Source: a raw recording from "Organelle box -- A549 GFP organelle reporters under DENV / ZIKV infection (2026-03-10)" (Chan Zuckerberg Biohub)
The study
Live A549 human lung adenocarcinoma cells, each well carrying one GFP-tagged organelle marker, were imaged in 3D every 6 h on a spinning-disk confocal in two uninfected wells, one dengue-infected well and one Zika-infected well.

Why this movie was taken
It is one of 16 fields from dengue well C4 with the SLC3A2 marker; the collection allows comparison with Zika (D4) and uninfected (A4, B4) wells. Fields of one well may overlap and are not independent replicates. Left: GFP-tagged SLC3A2, a plasma membrane marker, as a maximum projection that may not span the whole cell depth (gamma 0.7, fixed contrast; brightest parts can saturate). Right: label-free phase of the same field, one plane, reconstructed from brightfield. There are only 4 frames, at 0, 6, 12 and 18 h after the first; filming began a few hours after virus was added, dose not given. Scale 0.353 µm per pixel. No channel shows which cells are infected. Cells can move, divide or detach unseen between frames. Bleaching, drift and focus are uncorrected. The field was not chosen for any event.

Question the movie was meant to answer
Do the plasma membrane marker, cell shape or cell number change over 18 h in a dengue-exposed well, and does any change differ from uninfected wells?

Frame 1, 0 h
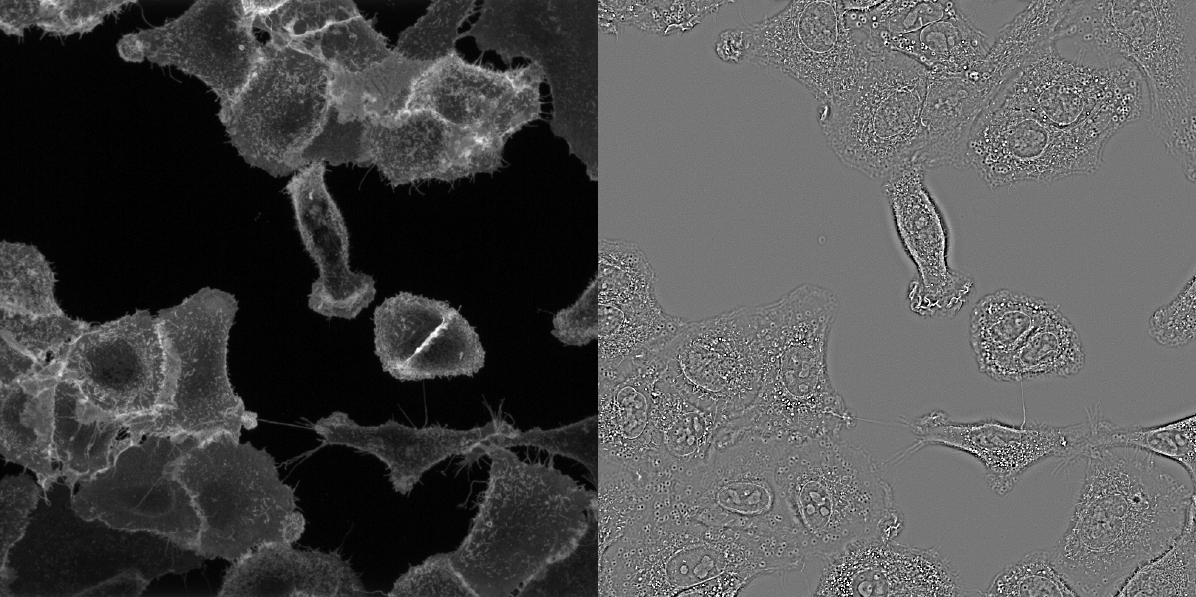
These A549 lung carcinoma cells outline themselves with GFP-tagged SLC3A2 (CD98 heavy chain). From other work, this glycoprotein is made in the ER, carries amino acid transporters such as LAT1 to the surface, and supports integrin signalling. Dengue virus enters by endocytosis, replicates on remodelled ER and leaves by the secretory route, so infection could plausibly alter SLC3A2 delivery, adhesion or survival. The experiment asks whether marker, shape or number changes over 18 h, and only the uninfected wells can tie a change to virus.

A few hours after exposure, the cells look healthy and attached. Most are spread in islands with open substrate between them, and phase shows intact nuclei and granular cytoplasm. SLC3A2 marks short microvillus-like projections on the upper surfaces and is brighter at contacts, where two membranes meet and stack in the projection. Its level differs between neighbours, probably from uneven expression or cell height.

One elongated cell extends a broad, ruffled lamella into free space, suggesting migration, while spindle-shaped cells nearby hold thin fibres. Beside them, a compact pair, one nucleus each, shares a straight, bright interface; they are probably recent daughters, though the division was not filmed. Nothing here reveals which cells are infected.

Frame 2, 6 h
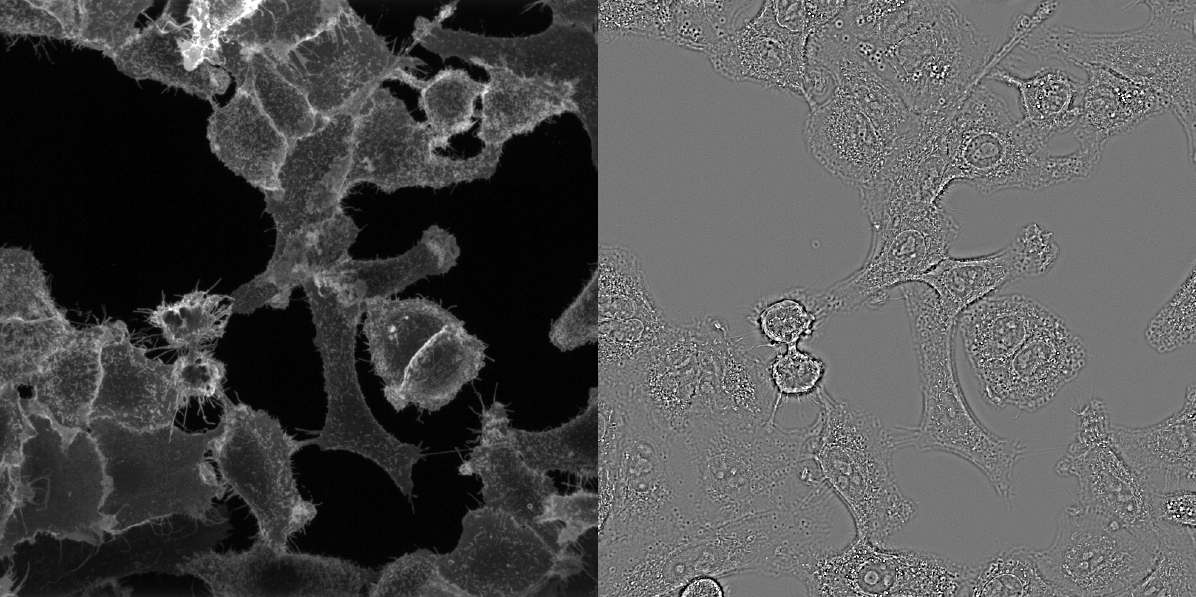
The cells are still migrating and dividing, so dengue exposure has not visibly halted either in this field. Where open substrate separated the upper island from the cells below, several elongated cells now form a branching bridge, one ending in a ruffled lamella and another in a broad, fibre-trailing foot. This probably reflects actin-driven protrusion and crawling, but 6 h gaps prevent sure tracking of the earlier lone migrating cell.

At the lower island's edge, two small round cells joined by a narrow neck are in late cytokinesis. SLC3A2 outlines their long surface fibres, many probably retraction fibres that keep rounded cells anchored and guide respreading. Phase shows another round cell at the lower edge, mitotic or detaching.

The compact pair has stayed together and spread slightly, while its interface has dimmed by nearly a fifth and curved, perhaps as the tall contact relaxes. A few compact SLC3A2 spots now lie over one partner, either internalised marker or folded membrane. Elsewhere SLC3A2 still marks surfaces and contacts. One very bright patch in the upper island is probably overlapping, ruffled membrane of strongly expressing cells, since phase shows flat cells there and no rounded or dying one.

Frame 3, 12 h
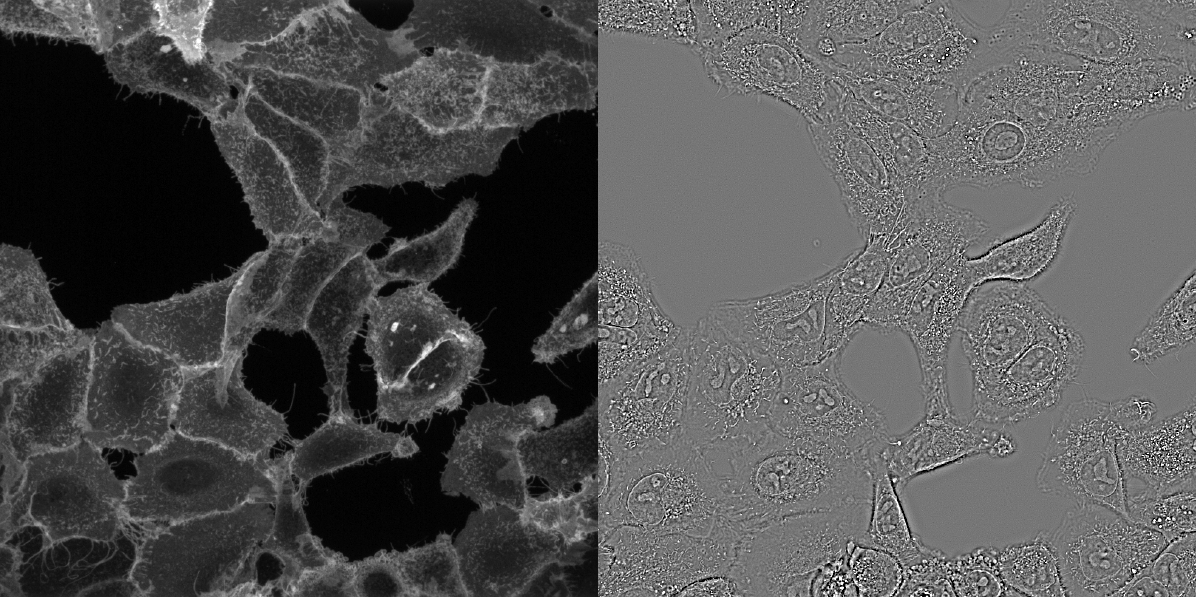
The migrating cells have closed the gap: the branching bridge now joins the lower island, and flat cells meet along continuous SLC3A2-bright contacts around a small patch of bare substrate. Crawling and respreading probably achieved this together. The two round cells in late cytokinesis are gone, and flat cells with clear nuclei occupy their place. These are probably the daughters readhering after division, though the 6 h gap prevents certain tracking.

The broad trailing foot has withdrawn, leaving a faint dotted SLC3A2 residue where its tip had been, probably membrane torn from retraction fibres. A wedge-shaped cell now lies near that site; it could be the same cell or a neighbour.

The compact pair stays put, and its interface has regained most of its brightness, weakening the idea of a steadily relaxing contact. Its SLC3A2 spots are larger and now lie over both partners; a cell at the field's edge and one in the upper island have similar ones. They could be endosomes, lysosomes or membrane folds; infection cannot be inferred. At the lower edge a cell has rounded with bulges, and its neighbours' margins carry SLC3A2-lined bubbles about 2 µm across, probably blebs from division, detachment or stress. Most cells keep surface-dominated SLC3A2, without widespread loss.

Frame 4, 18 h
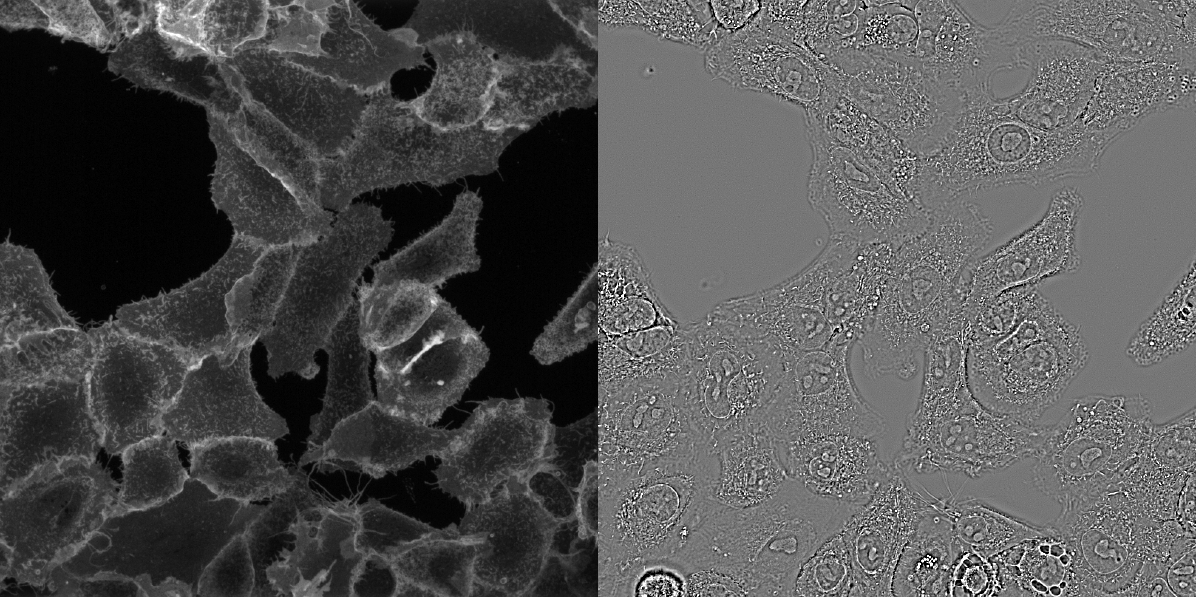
The cells keep closing bare substrate and probably still divide, so 18 h of filming shows no general arrest. The central patch has narrowed as one bridge cell pushes a broad lobe into it and the neighbouring stalk-like cell widens; the wedge-shaped cell now touches the cells on either side. Where one large flat cell lay in the lower island, two compact, SLC3A2-rimmed cells meet at a narrow point, each with a nucleus. They are probably respreading daughters, though the division was unseen.

The compact pair has changed most: an oval, microvillus-covered cell lies beside a shorter, bright interface. Phase shows three nuclei there, the middle one small and indented, so one partner divided or a neighbour climbed over it; contraction alone does not explain this. The spots disappear where the oval cell lies, but the other partner keeps two. The dotted residue keeps its place and pattern, supporting shed, substrate-bound membrane.

At the lower edge, one flat cell and the rounded cell beside it hold clear vacuoles up to about 5 µm wide, without evident SLC3A2 rims; another round cell is mitotic or dying. SLC3A2 remains mainly at surfaces but is about 12% dimmer per cell-covered area than at 12 h. Neither change identifies infected cells.

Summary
These A549 cells spread, crawl and divide on open substrate while keeping SLC3A2 mainly on their surfaces. From other work, SLC3A2 partners amino acid transporters and supports integrin signalling (PMC10562705), so it belongs at membranes that feed and anchor cells. At 0 h the cells form separate islands around a lone, lamella-bearing cell and a compact pair. By 6 h elongated cells bridge toward the lower island, and two round cells joined by a neck are completing division, with fibres anchoring them. By 12 h the bridge has joined that island, and flat cells occupy the division site, probably respread daughters. By 18 h a broad lobe narrows the central gap, and two compact cells suggest another, unseen division. The compact pair keeps its place through 12 h; at 18 h three nuclei lie there, from a division or an intruding neighbour. Cells at the lower edge round and bulge at 12 h, and two there are vacuolated at 18 h. Protrusion, adhesion and division probably act together to fill free space.

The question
The movie answers partly. Cell shape and arrangement change clearly: islands join between 0 and 12 h and the gap narrows by 18 h. Cell number in the field rises: cover grows from about 54% to 73%, and a rough hand count of nuclei from about 27 to 41, through division and perhaps entry across the edges. Cover in three uninfected fields grows similarly, from 53-56% to 76-80%, so no loss of growth shows. SLC3A2 stays predominantly at surfaces and contacts, but its mean brightness per cell-covered area at 18 h is about 10% below 0 h here and 19% below in a second dengue field, while the three uninfected fields, from both wells, stay level or rise by up to 11%. One Zika field ends about level. This could be reduced SLC3A2 delivery, thinner cells, well position or focus. With one dengue well, few fields and no infection marker, it is a lead rather than a dengue effect.

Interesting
First, large SLC3A2 spots appear over the compact pair by 6 h and grow by 12 h; at 18 h they are lost only where the oval cell lies. Similar spots grow in a flat cell of an uninfected field, so they need no virus. Endocytic traffic or folded membrane could explain them; the 3D stacks, endosome and lysosome markers and imaging every few minutes would test this.

Second, two adjoining cells hold large vacuoles at 18 h. Comparable vacuolated cells appear at 18 h in another dengue field and a Zika field, but I saw none in three uninfected fields, whose granular cells hold only small droplets. From other work, Zika causes ER-derived vacuoles and paraptosis-like death in several human cell types (PMC9555206), and dengue exposure vacuolates blood monocytes (PMC8121593). No evident SLC3A2 rim surrounds the vacuoles, which weakly disfavours fresh macropinosomes. Confidence in a viral cause is low to moderate; an ER marker, staining for viral envelope or NS3, and scoring vacuolated cells blind across all wells would test it.

Third, cells may follow existing neighbours when bridging gaps, since the bridge forms and then fills while nearby open substrate stays bare. Contact guidance is plausible, with low to moderate confidence; fast tracking with SLC3A2 knockdown or integrin blocking would test it.

